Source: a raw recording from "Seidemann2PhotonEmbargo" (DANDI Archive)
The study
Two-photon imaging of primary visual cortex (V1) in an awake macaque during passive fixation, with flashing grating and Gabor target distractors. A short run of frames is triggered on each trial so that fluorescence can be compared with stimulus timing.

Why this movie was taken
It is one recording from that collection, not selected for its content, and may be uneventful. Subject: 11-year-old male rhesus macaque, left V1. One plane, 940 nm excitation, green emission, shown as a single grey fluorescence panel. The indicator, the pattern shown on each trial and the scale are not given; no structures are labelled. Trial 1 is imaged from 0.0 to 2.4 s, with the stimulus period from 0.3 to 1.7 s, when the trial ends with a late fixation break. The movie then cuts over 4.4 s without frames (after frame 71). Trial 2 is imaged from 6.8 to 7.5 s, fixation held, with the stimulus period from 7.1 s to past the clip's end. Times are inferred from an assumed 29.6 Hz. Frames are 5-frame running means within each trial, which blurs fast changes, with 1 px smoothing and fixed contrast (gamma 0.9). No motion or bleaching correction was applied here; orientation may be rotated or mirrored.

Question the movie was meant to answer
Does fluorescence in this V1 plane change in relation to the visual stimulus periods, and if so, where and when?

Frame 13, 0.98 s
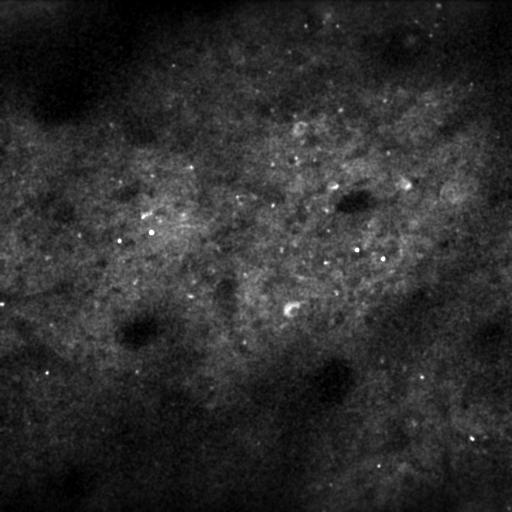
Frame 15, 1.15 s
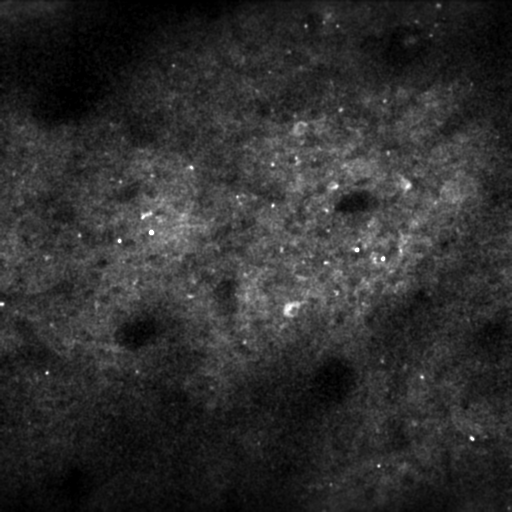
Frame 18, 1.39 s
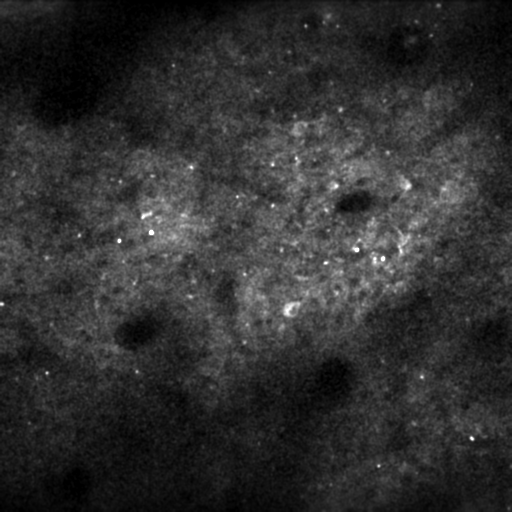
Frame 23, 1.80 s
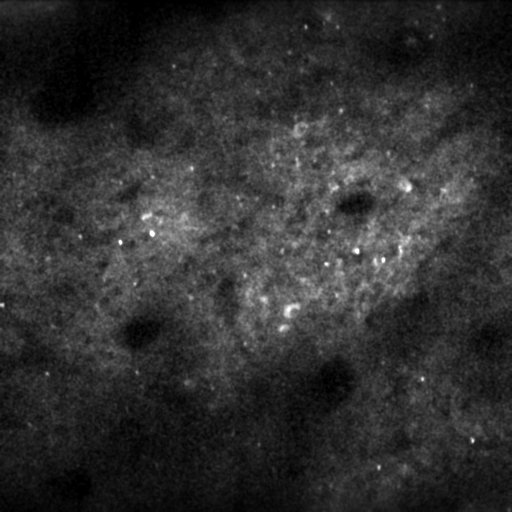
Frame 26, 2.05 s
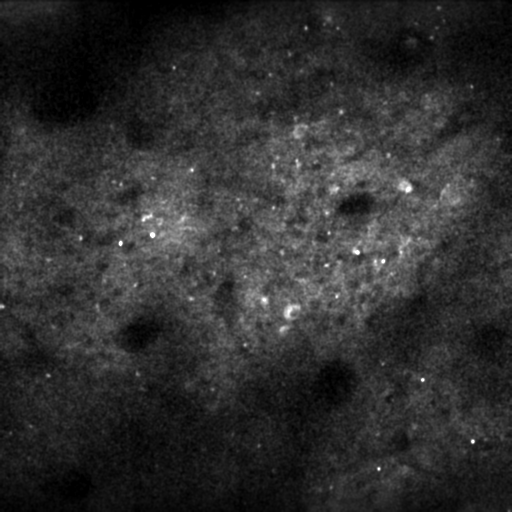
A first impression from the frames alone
One part of the neuropil brightens twice in trial 1, about 1.0 s apart in real time. Seen: this region rises about a third above baseline from about 0.1 s after onset, falls back while the stimulus period continues, rises again by about 20%, then decays after offset. The left-hand cluster stays nearly level during both rises, although bright neuropil appears continuous between the two areas with no obvious vessel along the border. Established: V1 inputs and tuning are spatially organised, and the stimuli are described as flashing. Inference: two flashes may have driven one functional domain. A spontaneous fluctuation or a body rhythm that happened to align with onset remains possible, because only one trial shows it.

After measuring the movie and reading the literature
A visual cortex patch brightens twice during stimulation
In the single complete trial, a patch of a monkey's visual cortex brightened just after the visual stimulus period began and again about one second later, much more than its surroundings; this fits ordinary responses to flashed pictures, but the flash times are not recorded.

The decisive tests cannot be run: this clip has one complete trial and no flash times, blanks or eye traces, and no other movie exists. What follows is a description of one trial with an inferred cause.

Neurons in primate visual cortex that prefer similar stimuli or look at neighbouring parts of the scene sit together, so a flashed pattern is expected to light one patch more than its neighbours.

The first reader's description holds in 1 of 1 complete trial. Tissue right of and below the dark oval brightens by 34%, returns to baseline, brightens again by 20%, and falls. The first rise begins about 0.05 to 0.19 s after listed onset, depending on how averaged frames are labelled. The second follows 0.98 to 1.01 s later and its fall begins as the stimulus period ends. Of 173 tiles, 30 rise over 15% the first time and 18 the second, 16 being shared.

Several measurements narrow the claim. The patch is not alone: the field's median tile rises 7 to 9%, and the top centre and left cluster follow the same time course weakly (r=0.96 and 0.79). The left cluster is nearly level at 4%, not silent, and brightens separately after offset. There is no sharp border.

Artefacts are unlikely. Drift peaks while the first response is fading, neighbouring texture changes little during both rises, and the unregistered trace is the same. Dark tissue gains only a few counts. In still stretches without stimulus no tile rises over 14%; however, gross displacement at frames 67-71 lifts some tiles by up to 23%, so motion can mimic such changes in general. Averaging five frames blurs both rises equally and cannot create the second.

In trial 2 the patch changes by 2% in the first 0.4 s while other areas brighten. That map is moderately reproducible (r=0.59) and shares 1 strongly responding tile with the first rise. A different stimulus would explain this, but so could eye position.

The best explanation is a response of one functional or retinotopic patch to two presentations. Evoked activity is very likely (about 90%); two discrete flashes are likely (about 70%) but untested, since an eye movement could refresh the response to a constant image. Which map the patch belongs to cannot be told.

No paper was found for this recording. The nearest opened paper, PMC4956408, shows widefield V1 signals following each flash, with orientation columns; PMC8055908 shows patchy two-photon maps to flashed stimuli. Only a single-trial example remains, so the finding is real and ordinary.

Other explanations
1. Eye movements refreshing a constant stimulus, or a transient followed by a later second response. FOR: no eye trace is supplied, so it is untested. AGAINST: the stimuli are recorded as flashing and the interval is close to 1.0 s. About 18%.
2. Spontaneous activity aligned by chance. FOR: one trial, no blanks; the left cluster has a local rise of up to 14% after offset. AGAINST: size, onset timing, map repeat, and a decay at stimulus end. About 7%.
3. Motion, focus or body rhythm. FOR: drift of 2.5 px at frames 22-30; displacement at frames 67-71 raises 15 of 173 tiles over 10%; texture match inside the patch drops 0.87 to 0.75. AGAINST: drift peaks during the fall, the texture of neighbouring areas is nearly unchanged in both rises, and the unregistered trace is the same. About 3%.
4. Screen light leak, detector gain or a global brightness change. FOR: dark tissue follows the patch (r=0.86) and the field median rises 7-9%. AGAINST: dark tissue gains only 2-5 counts (up to 8 at upper left) against 66-111 in the patch. Under 1% for the patch; it may explain part of the wider rise, as may scattered or out-of-focus signal.
5. Uneven labelling as the whole account of selectivity. AGAINST: the left cluster is brighter at baseline yet changes by 4%, and trial 2 drives dimmer areas. About 3%.

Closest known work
Nearest opened: PMC4956408 (passages): widefield GCaMP6f in V1 of fixating macaques; gratings flashed at 4 Hz gave a signal entrained to each cycle, with orientation maps; other stimuli were flashed 2-3 times per trial at 2 Hz. Same: repeated response to each flash, columnar patterning. Differs: widefield, faster flashes with no return to baseline, averaged trials. Left as new: nothing in kind, only a single-trial two-photon example.
PMC8055908 (passages): two-photon imaging of macaque V1 with flashed uniform colour and patchy change maps. Differs: dye, colour stimuli, 2-3 Hz.
PMC10990486 (passages): two-photon ocular-dominance maps in awake macaque V1. Differs: cells, averaged.
PMC6101413 (passages): two-photon awake macaque V1 with 1 s stimuli and tuned cell responses. Differs: cells, optogenetics.
PMC11838743 (passages): flashed gratings at 2-33 Hz, widefield voltage and calcium. Differs: widefield, faster.
PMC13148820 and PMC7738493: abstract openings only, not opened; two-photon studies of V1 coding and maps.

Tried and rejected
Motion, focus and saturation as the cause. Light or gain change. Trial 2 as a repeat of the same patch: the field mean rises similarly, but the maps differ (r=0.12). Relative-change maps exaggerated dark corners, so absolute change was used too. A sharp border. Running mean and excerpting: averaging five frames blurs and shifts both rises alike by up to about 2 frames (simulation), so it affects latency but not the interval, and it cannot make a second hump from one (established mathematics; the simulation's own peak count was unusable because of its flat top). Single-plane projection is not involved. The excerpt's short length is what leaves trial 2 unresolved. The lower-left decline (-42 to -48 counts) starts near onset and does not follow the two rises; not pursued.

